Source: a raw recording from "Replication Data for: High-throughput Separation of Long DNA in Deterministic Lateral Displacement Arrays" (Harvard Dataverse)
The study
The authors push purified, dye-stained DNA by pressure through PDMS micropillar arrays that sort by size (deterministic lateral displacement). They vary DNA length, concentration, flow speed and array geometry, and record where across the channel the DNA travels. There are no cells or enzymes; motion is passive transport.

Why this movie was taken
It is one of a series comparing two arrays with similar nominal critical size but different row shift (1/50 in device 1, 1/20 in device 2) at several pressures. Here phage T4 DNA (166 kbp, 2.3 µg/mL, 0.9x TE with Pluronic, 22 °C) runs through device 2 at 500 mbar, about 4100 µm/s in the gaps. The view is the array's outlet region; sample was fed in along one side beside DNA-free buffer. Grey is widefield fluorescence of a YOYO dye on DNA; pillars (pitch about 12 µm) are unstained. Flow is inferred to run bottom to top. 40x, about 0.4 µm/pixel (inferred), field about 205 µm wide. 220 consecutive frames, 51.7 ms apart, 50 ms exposure, 54.28-65.61 s of a 120 s recording; flow start unknown. DNA crosses roughly the whole field per frame, so moving molecules are blurred and apparent pattern motion may be aliased. Light smoothing, fixed contrast, gamma 0.7.

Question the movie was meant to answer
Where across the width does long DNA travel at the outlet of this array at this flow speed, and does that change over time?

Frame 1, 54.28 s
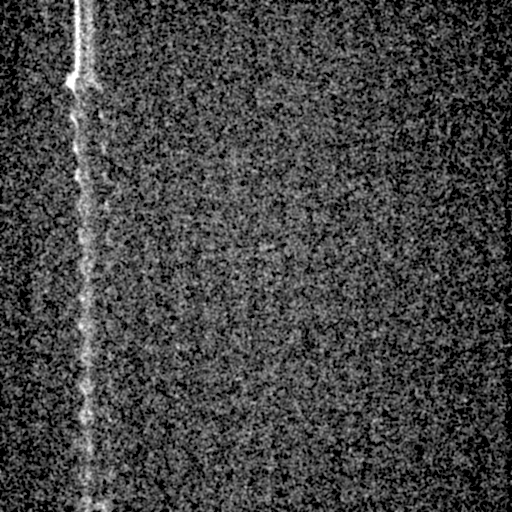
The system is long phage T4 DNA, flexible coils carried passively by buffer through a pillar array. In deterministic lateral displacement generally, particles above a critical size are pushed aside at each pillar and follow the tilted rows, while smaller ones zigzag with the flow. DNA complicates this because it is soft: shear in the gaps can stretch a coil, and how it deforms and tumbles probably sets its effective size. The experiment asks where these molecules leave a 1/20-shift array at high flow, and whether that exit position holds.

At this moment the DNA is concentrated in a narrow stream near one side, with no distinct stream above the noise across the rest of the width. Only the last few upstream rows in view still shift sideways, away from that side; the final 11 rows line up, so most of the visible array delivers DNA rather than sorting it. The YOYO signal is beaded at the 12 µm pillar pitch, as expected if molecules crowd or slow between successive pillars. A weaker, broken track runs one row farther out near the exit. Beyond the last row, long dividers two pillar columns apart split the outlet into channels, and the main stream and outer track open into the same one. There DNA runs in one sharp lane along a divider and a fainter, broader one near mid-channel. The bright spot at the boundary could be DNA held there or locally crowded; one blurred frame cannot decide, nor show individual coil shapes.

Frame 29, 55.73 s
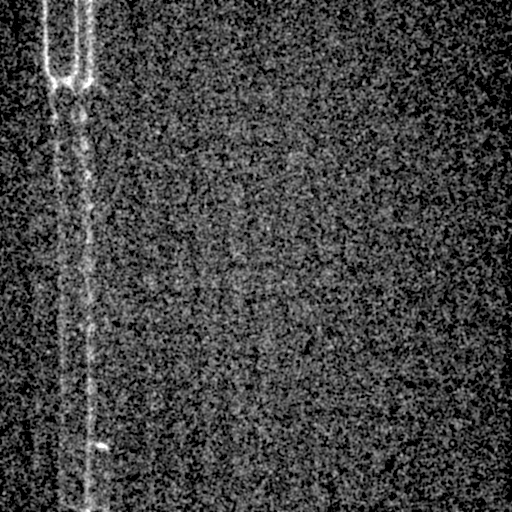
The DNA keeps leaving close to the same side, but its division among neighbouring lanes does not hold steady. The main stream stays in place, while a weaker track about one pillar pitch nearer that side comes and goes within a few tenths of a second. DNA also uses the row on the main stream's other side: at 54.38 s a beaded chain runs down it and bends into the main exit at the last row, and it is gone an exposure later. At 55.73 s the inner track is strong, and DNA leaves in three sharp lanes that branch at the last row. The rest of the width still shows no distinct stream, so this is switching between adjacent rows, not a drift across the array.

The bright boundary spot vanished by 54.54 s, which argues against permanently stuck DNA there. Around 55.47 s, deeper in the array, DNA outlined a pillar in a bright arc; by 55.73 s this was gone and a compact spot sat on the main lane's other side. Flow should smear freely moving molecules, so these are probably coils or clumps briefly slowed or hooked on pillars, perhaps diverting DNA around them. Elastic flow fluctuations or uneven DNA supply from upstream could also contribute.

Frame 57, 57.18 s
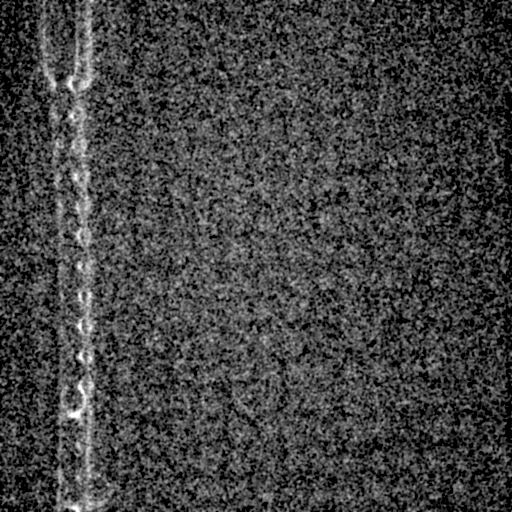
The DNA still leaves beside the same side, and its division among lanes keeps switching without a trend. At 56.09 s DNA ringed a pillar between the main stream and the lane nearest that side, and one exposure later that lane's exit was the brightest line of all. This order is what hooked DNA shedding or slipping into the neighbouring row would give. The lane almost disappears by 56.45 s, when most DNA leaves through one intense neighbouring line, then returns by 56.71 s and is weaker at 57.18 s than at 55.73 s.

DNA now marks a pillar between the two tracks with a bright arc. A compact spot sat there from 56.92 to 57.02 s, was absent at 57.07 s and returned at 57.13 s, so coils or clumps probably arrive repeatedly and stay only briefly, rather than one being held throughout. Downstream of the arc, the main stream brightens on both flanks of successive pillars; upstream it is smoother. Probably the caught DNA sheds molecules or nudges passing ones onto paths that split around the next pillars. A similar beaded stream at 56.45 s had only an arc on an outer pillar at the upstream edge of view, so hooking further upstream or uneven supply remains possible.

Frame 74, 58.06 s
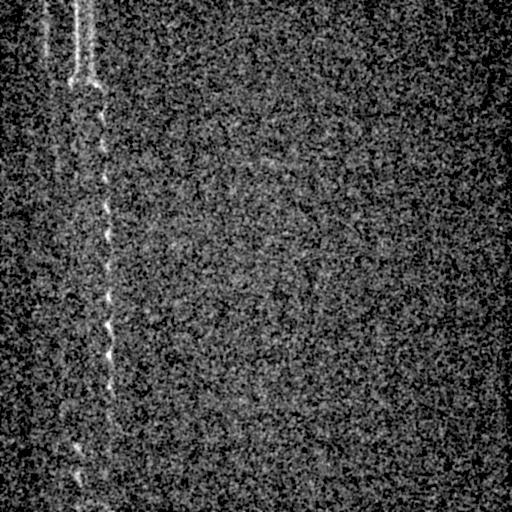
The DNA's near-continuous stream has broken up, and at this moment the clearest track runs one row farther from the side it has hugged. That track is a chain of sharp, pillar-spaced beads starting partway through the array. It is probably the path of one molecule or small clump during a single exposure, slowing beside each pillar. DNA took the same outer row at 57.54 s, as a full chain alongside the main stream that lasted one exposure, so this is a recurring brief side path, and not a lasting shift.

The pillar between the two inner tracks was fully ringed at 57.23 s and bare by 57.33 s; the lane nearest the side was strongest in between, at 57.28 s, as expected if the caught DNA slipped into it. Apart from the chain at 57.54 s, DNA then left mainly through the main stream until 57.75 s, before the side lane returned. Brief rings or spots marked other pillars further upstream, supporting short-lived hooking. The ring at 57.59 s had a fairly smooth stream downstream, weakening the idea that held DNA always splits it.

At the last row the shifted track bends back into the main exit channel, so the exit positions barely change. Gaps in supply or diversion further upstream could explain the break.

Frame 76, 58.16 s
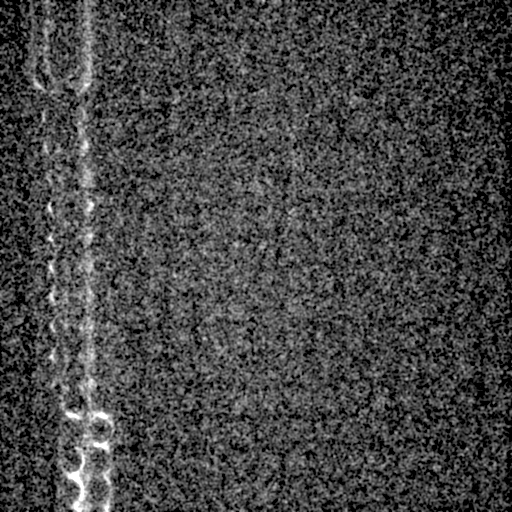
The sideways step lasts for a single exposure, which supports my reading of that beaded track as one molecule or small clump passing through. At 58.11 s the chain is gone and only faint DNA is left downstream. By 58.16 s the main stream has returned to its usual row, broader and more diffuse, with a beaded track about one row nearer the side. DNA therefore leaves in one broad lane and two weak ones near that side.

Upstream, DNA now outlines several neighbouring pillars in at least two columns, where only isolated spots were visible at 58.06 and 58.11 s. It is brightest between successive pillars along the flow, where flow is generally slow. This probably means a dense packet or entangled coils arriving and briefly draping pillars. Stretched T4 DNA is known to exceed 50 µm, so even one molecule could span several. The blur cannot separate these, nor show whether this packet feeds both downstream tracks.

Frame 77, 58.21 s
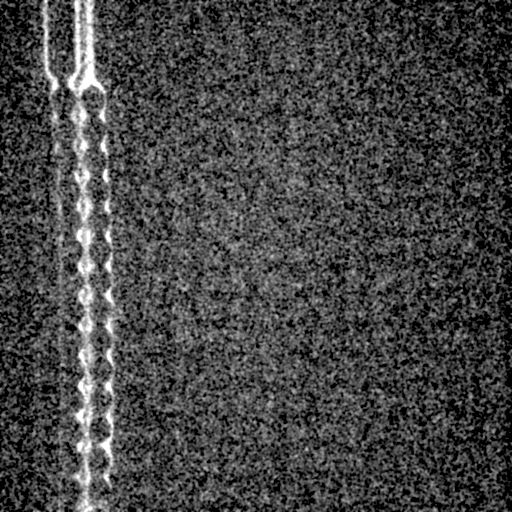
The dense DNA packet held upstream a frame ago has apparently let go and swept through the array. The pillars it draped at 58.16 s are now mostly bare, while downstream the main stream has become bright and strongly beaded, and a second chain of beads runs one row farther from the hugged side. The two draped columns line up with these tracks, so the packet probably fed both. The outer chain begins near a pillar that was draped, as expected if a molecule or clump unhooked during the exposure; at this speed 50 ms is enough to cross the field. A fresh arrival from upstream could look similar.

This is the strongest use of the outer row so far, after briefer or weaker chains at 54.38, 57.54 and 58.06 s, so it is a recurring path rather than a lone stray. Most DNA still converges at the last row because the outer row and the main stream open into the same outlet channel: the DNA leaves as two close, intense lanes, with one nearer the side. Bursts change the load in each lane more than the exit position.

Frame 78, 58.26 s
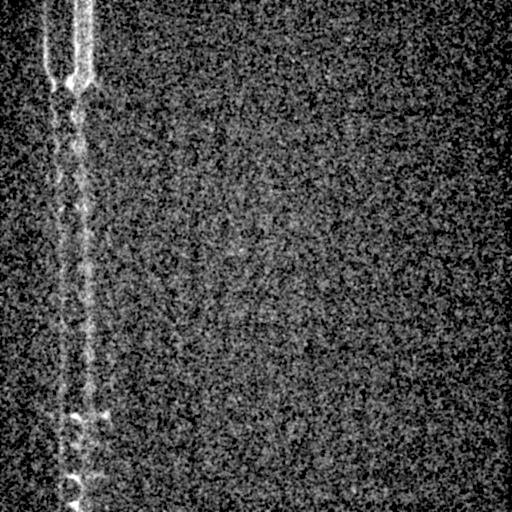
The burst has passed, and DNA is catching on pillars upstream again. The outer chain has vanished after one exposure and the main stream within the array is weak and diffuse, while the lane nearest the side is dimmer than at 58.21 s but still carries a clear exit line. This fits a packet sweeping through rather than a lasting shift outward.

Upstream, compact spots now sit on neighbouring columns of the same pillar row, and two rows further back DNA arcs around one pillar, with a faint trace reaching sideways toward the next column. These are probably newly hooked coils or remnants of the packet. One stretched molecule could span those gaps, but separate molecules would look similar. Little DNA continues downstream from the outer spot, so DNA reaching that column need not feed the outer row at once.

Beyond the last row, the two close lanes have merged into one broad, bright-edged band at the same position. Its strength relative to the array stream may be the burst's tail leaving, or slower flow in the outlet channel, which collects two pillar gaps.

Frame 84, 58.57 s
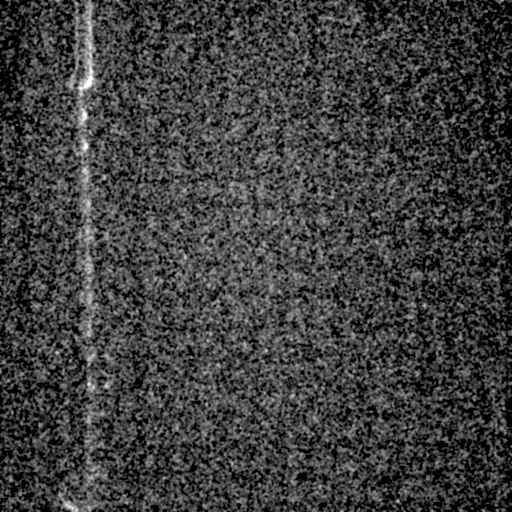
The DNA has collapsed into a single row. The exit of the lane nearest the side strengthened from 58.31 to 58.36 s, was still clear at 58.42 s and vanished by 58.47 s, while the main stream held its place. DNA now leaves only through the main exit, as a close pair of lines with the outer one stronger.

The catching site moved over the same interval. DNA stayed on pillars between the two tracks until about 58.37 s, and the side lane's exit outlasted it by about one exposure, roughly the travel time to the outlet. DNA then ringed a pillar just outside the main stream at 58.42 and 58.47 s. In the second exposure the ring was dimmer and a chain of beads ran down the outer row from it; by 58.52 s the ring was largely gone. This is the clearest support yet for hooked DNA shedding or unhooking into whichever row lies beside it, though free molecules passing by could look similar.

An arc is back on an inner pillar now; any DNA it sheds into the side lane would reach the exit only an exposure later. A shift in supply upstream is equally plausible.

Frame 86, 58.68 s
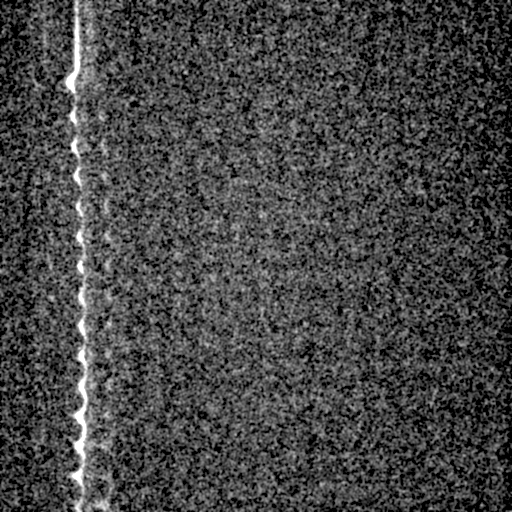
The DNA has sent a dense pulse down the main stream, which at 58.63 s was weak and diffuse. In one exposure it draws a sharp, continuous, scalloped path from pillar to pillar across the whole visible array, brightest on the flank nearest the hugged side. One large clump, or several molecules moving together, would explain so much DNA on so narrow a path. It stays beside the same pillar column and shows no hop to a neighbouring one.

Just before, DNA spots sat on that same flank at upstream pillars, where the pulse is now strongest, so held DNA may have unhooked; a fresh arrival would look similar. Weak beads also mark the outer row.

The pulse leaves through the inner of the two close exit lines, whereas the outer one dominated at 58.57 s. The flank a molecule follows at the last row probably decides which line it takes. The side lane, briefly spotted upstream, remains faint at the exit.

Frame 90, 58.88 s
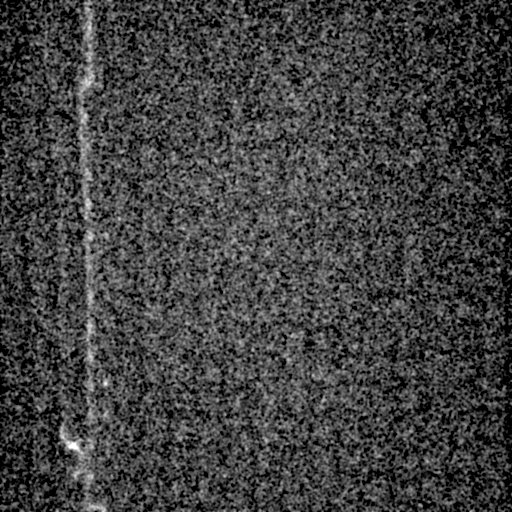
The dense DNA pulse has drained out, and the little DNA still flowing now follows the outer flank of the same pillar column. The pulse left the upstream rows by 58.73 s, while DNA still ringed downstream pillars on both flanks and filled both close exit lines. At 58.78 s it favoured the inner flank and inner line; at 58.88 s a weak, smooth stream feeds only the outer line. This supports the idea that the last flank followed selects the exit line, a shift of only a few micrometres within one row.

The side lane briefly carried its own DNA: beads marked its upstream half at 58.78 s, then its downstream half and exit at 58.83 s. One molecule or clump passing through fits this, at a speed compatible with the expected flow, though separate molecules remain possible.

DNA now drapes a pillar between the two tracks, probably a newly hooked coil or clump. The side lane is again nearly empty, so hooking there need not feed it immediately.

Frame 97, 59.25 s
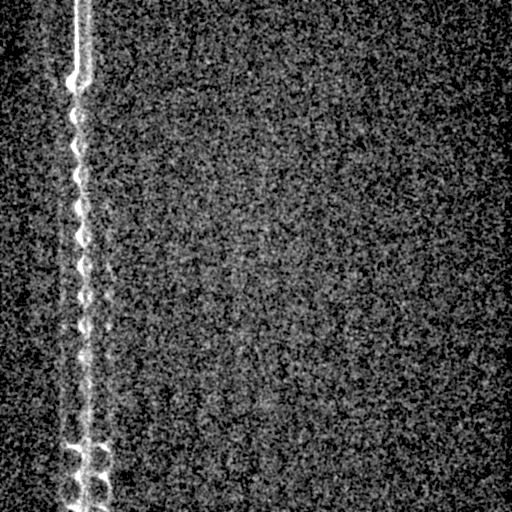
The DNA has delivered a second dense pulse down the main stream, about 0.6 s after the last, with more DNA close behind. Before it, DNA ringed a pillar just outside the stream at 58.94 s, and by 59.04 s the sparse signal was spread over the side lane, main stream and outer row. At 59.19 s a bright, scalloped thread filled the upstream main stream; by 59.25 s intense beads run to the last row, as expected if that packet crossed most of the field in one exposure.

The pulse again hugs the inner flank and leaves mainly by the inner exit line, strengthening the link between last flank and exit line. The outer line is weaker and the side lane, used at 59.14 s, is faint.

Behind the pulse, DNA outlines pillars in both columns flanking the main stream, as at 58.16 s. This could be the packet's tail catching or another packet arriving. Dense DNA thus seems to come in recurrent bursts, probably from clumping or uneven supply, without moving the main exit.

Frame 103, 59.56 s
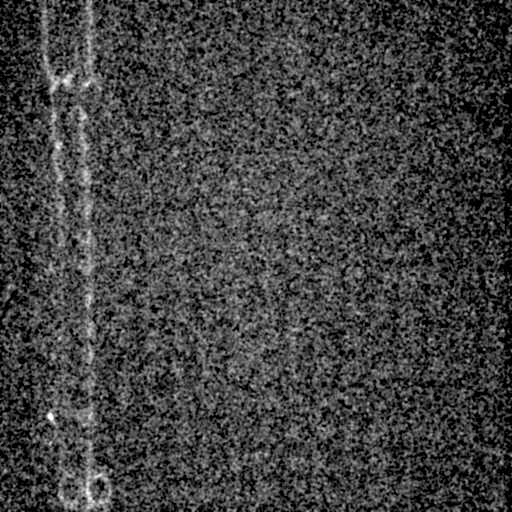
The DNA has sent a third dense pulse down the main stream and largely drained again. After the second pulse faded, DNA crowded the upstream main stream and draped the pillars between it and the side lane at 59.40 s; by 59.45 s a scalloped thread ran to the last row. About 0.2 s separates this pulse from the second, against 0.6 s before, so the bursts are irregular, which fits uneven supply or catch-and-release of clumps better than a steady cycle.

The dense pulse again took the inner exit line, while the dilute DNA after each of these two pulses fed mainly the outer one. Packet size or crowding may therefore bias which pillar flank DNA follows.

DNA now occupies only the downstream half of the side lane and its exit, probably a trailing packet. A compact spot sits on a pillar column beyond that lane, nearer the hugged side, one row downstream of a similar spot at 59.51 s. It could be a coil re-hooking or a separate molecule. Upstream, DNA rings pillars on both sides of the main stream.

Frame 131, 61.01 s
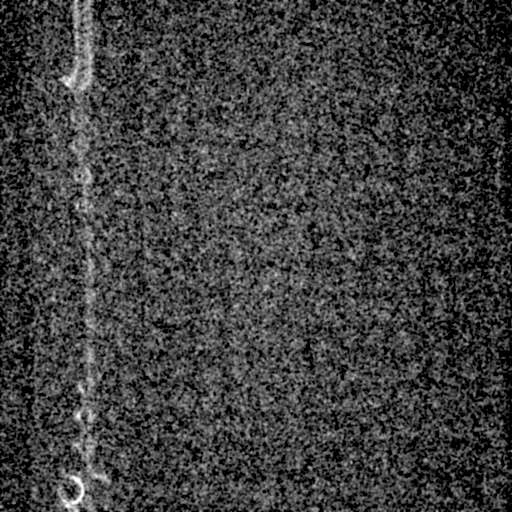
The DNA keeps the same main exit while its load rises and falls. Another dense pulse took the inner exit line at 59.71 s; the main stream was again strongly beaded at 60.28 s and thinned to a weak single track by 60.75 s. At 60.85 s a burst loaded the side lane, main stream and outer row together, and an exposure later the side lane's exit was the brightest line; it is empty again at 61.01 s. After nearly 7 s there is still no outward drift, which favours uneven supply and local catching over a change in sorting.

That burst brought the clearest holding so far. DNA ringed one pillar just outside the main stream in four successive exposures, from 60.80 to 60.96 s, although flow should carry free DNA past a pillar in a few milliseconds. At 60.85 s DNA also draped inner pillars, just before the side lane brightened, as expected if part of it slipped into that row. DNA now almost encircles the ringed pillar's neighbour between the two tracks, probably caught there anew as a long coil wrapped around both flanks or as several molecules.

Both close exit lines are filled although the array stream is weak, so my suggested link between packet size and pillar flank looks looser, unless this is a pulse's tail.

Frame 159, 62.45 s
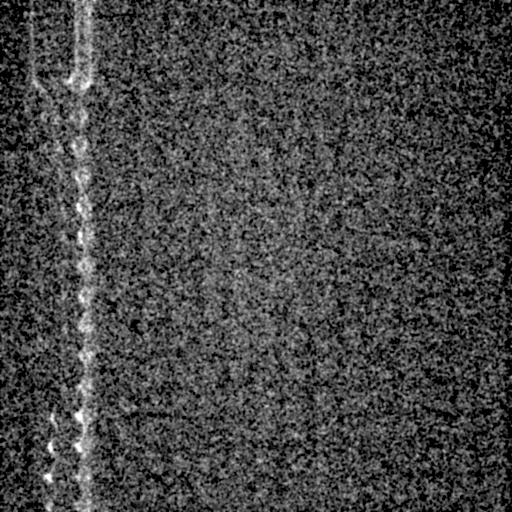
The DNA still leaves through the same exit, but how much each row carries keeps changing. At 61.06 s it spread thinly over four rows, including a beaded track one row beyond the side lane, the nearest to the hugged side yet; by 61.31 s it had almost drained. At 61.73 s the side lane carried about as much as the main stream, just downstream of a pillar ringed with DNA, which is the pillar ringed at 61.01 s and has probably caught DNA anew, perhaps splitting it between the two rows. By 61.99 s a ring sat one column outward and beads ran down the outer row from it. That row stayed in use for four exposures, to 62.14 s, the longest so far, so several molecules or a spread-out packet probably took it. This again supports hooked DNA shedding into a neighbouring row, although a shift in supply could look similar.

Now both pillars are clear and the main stream is evenly beaded, feeding both its exit lines. In the side lane, beads sit upstream on the inner flank, and the weak exit line lies about 6 µm nearer the side than at 61.73 s, when DNA followed the outer flank. The link between flank and exit line therefore probably holds here too, though these beads have not visibly reached the exit.

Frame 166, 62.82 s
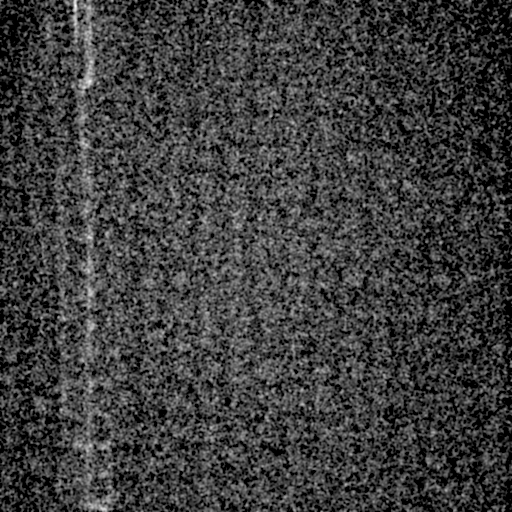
The DNA has sent another burst through several rows and then nearly drained, leaving a thin main stream. DNA entered the outer row at 62.55 s, with beads only in its upstream half; they reached the last row by 62.61 s, persisted at 62.66 s and were fading at 62.71 s. Like the use of this row around 62.0-62.1 s, it lasted longer than the early single-exposure chains, so several molecules or a spread-out packet probably took it, still converging on the main exit channel.

At 62.71 s DNA formed a sharp C around a pillar between the main stream and side lane. It was gone by 62.76 s, when the side lane's exit had strengthened, as expected if a long coil hooked and released. However, side-lane signal also ran upstream of that pillar, so shedding cannot be its only source.

Now the stream bends into the outer exit line, while the inner line is bright only beyond the last row, probably a departing pulse tail. This supports dilute DNA favouring the outer line and suggests why both lines can appear filled behind a weak stream.

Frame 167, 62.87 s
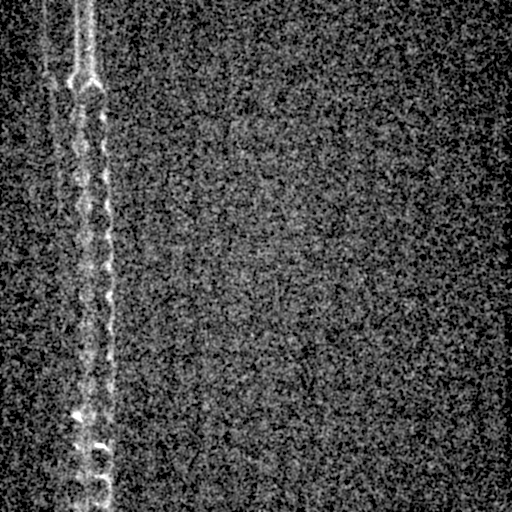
Another DNA burst has reached the array exit within one exposure, loading the main stream and outer row together. At 62.82 s DNA formed only faint marks around a few upstream pillars. Those pillars, between the two tracks, now carry bright arcs on their downstream faces and outer flanks, with a compact spot on the main stream's inner side. A packet has probably arrived, with some coils hooking there while others pass or unhook into the outer row. A packet already split upstream could look similar.

The outer row's DNA forms sharp beads, suggesting one clump or a few molecules on nearly the same path; the main stream's DNA is broader and lies on both flanks, as expected for more varied paths.

At the last row, DNA from the outer row and from the main stream's outer flank meets behind one pillar and feeds the outer exit line, while inner-flank DNA feeds the inner line. The outer line therefore does not by itself identify main-stream flank or dilute DNA, which qualifies my earlier reading. The side lane is weak, and the exit positions still hold.

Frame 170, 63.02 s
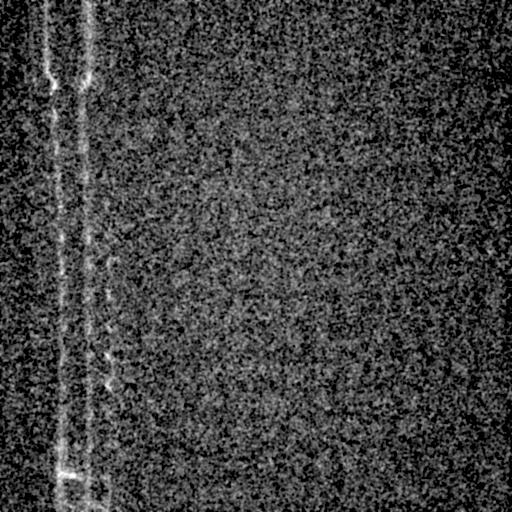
The DNA has drained its burst and then split again, this time mainly between the main stream and the side lane. By 62.92 s the outer row and upstream arcs were gone, so those coils or clumps released within about a frame. At 62.97 s a beaded main stream fed mostly the inner exit line, while DNA gathered at the most upstream visible pillars.

Now DNA drapes the downstream face of a pillar between the two tracks and faintly outlines its outer neighbour. The side lane runs continuously from the draped pillar's flank to the exit, so that site is probably splitting or shedding DNA. DNA already separated further upstream could look similar.

Beads mark only part of the outer row, joining neither the outlined pillar nor the exit. They may be one molecule delayed by brief hooking. The thin main stream again favours the outer exit line, consistent with the dilute-DNA tendency; there is still no outward drift.

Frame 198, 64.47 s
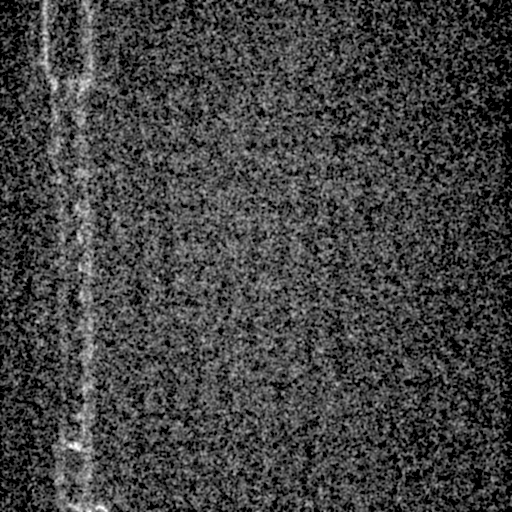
The DNA has passed through at least two more load-and-drain rounds without moving its exit. By 63.49 s it draped several successive pillars in both columns flanking the main stream. Beads then moved down the outer row at 63.54 and 63.59 s, one to two exposures after the outer pillars were draped, as expected if shed DNA needs that long to travel. At 63.69 s a dense scalloped thread filled much of the main stream, and by 63.75 s one intense inner exit line remained with the upstream pillars nearly bare. DNA caught again by 64.01 s, winding continuously past two successive outer pillars while the outer row carried beads. One stretched T4 molecule could span that distance, though a clump or motion blur could draw the same path.

Catching then settled on the inner column. DNA marked the same inner site in every exposure from 64.16 s until now, about 0.3 s, whereas earlier marks there mostly lasted one exposure. The outer row emptied and the side lane stayed loaded over that period. This supports catching site biasing row choice, whether one clump stays caught or new DNA keeps replacing it.

Now the DNA is sparse: a diffuse main stream favours the outer exit line, as earlier dilute phases did, and the side-lane exit outshines its upstream track, suggesting a departing packet.

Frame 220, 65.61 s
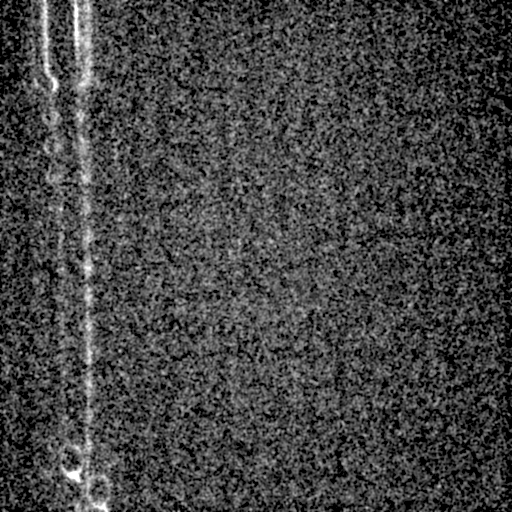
The DNA ends the recording in the same few lanes near one side, still with no outward drift over 11 s. At 64.68 s the side lane briefly overtook the main stream, as a sharp beaded chain through the array to its exit, probably one clump or several molecules on one path. Until then DNA had marked the same inner pillar site in 11 successive exposures, while the side lane's load rose and fell; catching there therefore favours the side lane without fixing its load.

Catching then moved outward, and the row choice followed. DNA draped an outer pillar at 64.73 s, and an exposure later a strong beaded chain filled the outer row to the last pillars. Outer pillars were marked again at 65.04 s and the row filled at 65.09 s; beads re-entered it at 65.14 s and it filled once more at 65.19 s. All this DNA still left by the main exit channel. At 65.25 s a fairly strong main stream fed mainly the outer exit line, weakening the link I proposed with dilute DNA, yet a dense thread at 65.50-65.55 s again took the inner line.

DNA now rings two neighbouring upstream pillars, brightest on their upstream faces if flow is as inferred. A hooked coil trailing arms past both flanks would look like this, though several molecules could too. Uneven supply plus transient hooking probably varies lane loads around a stable exit.

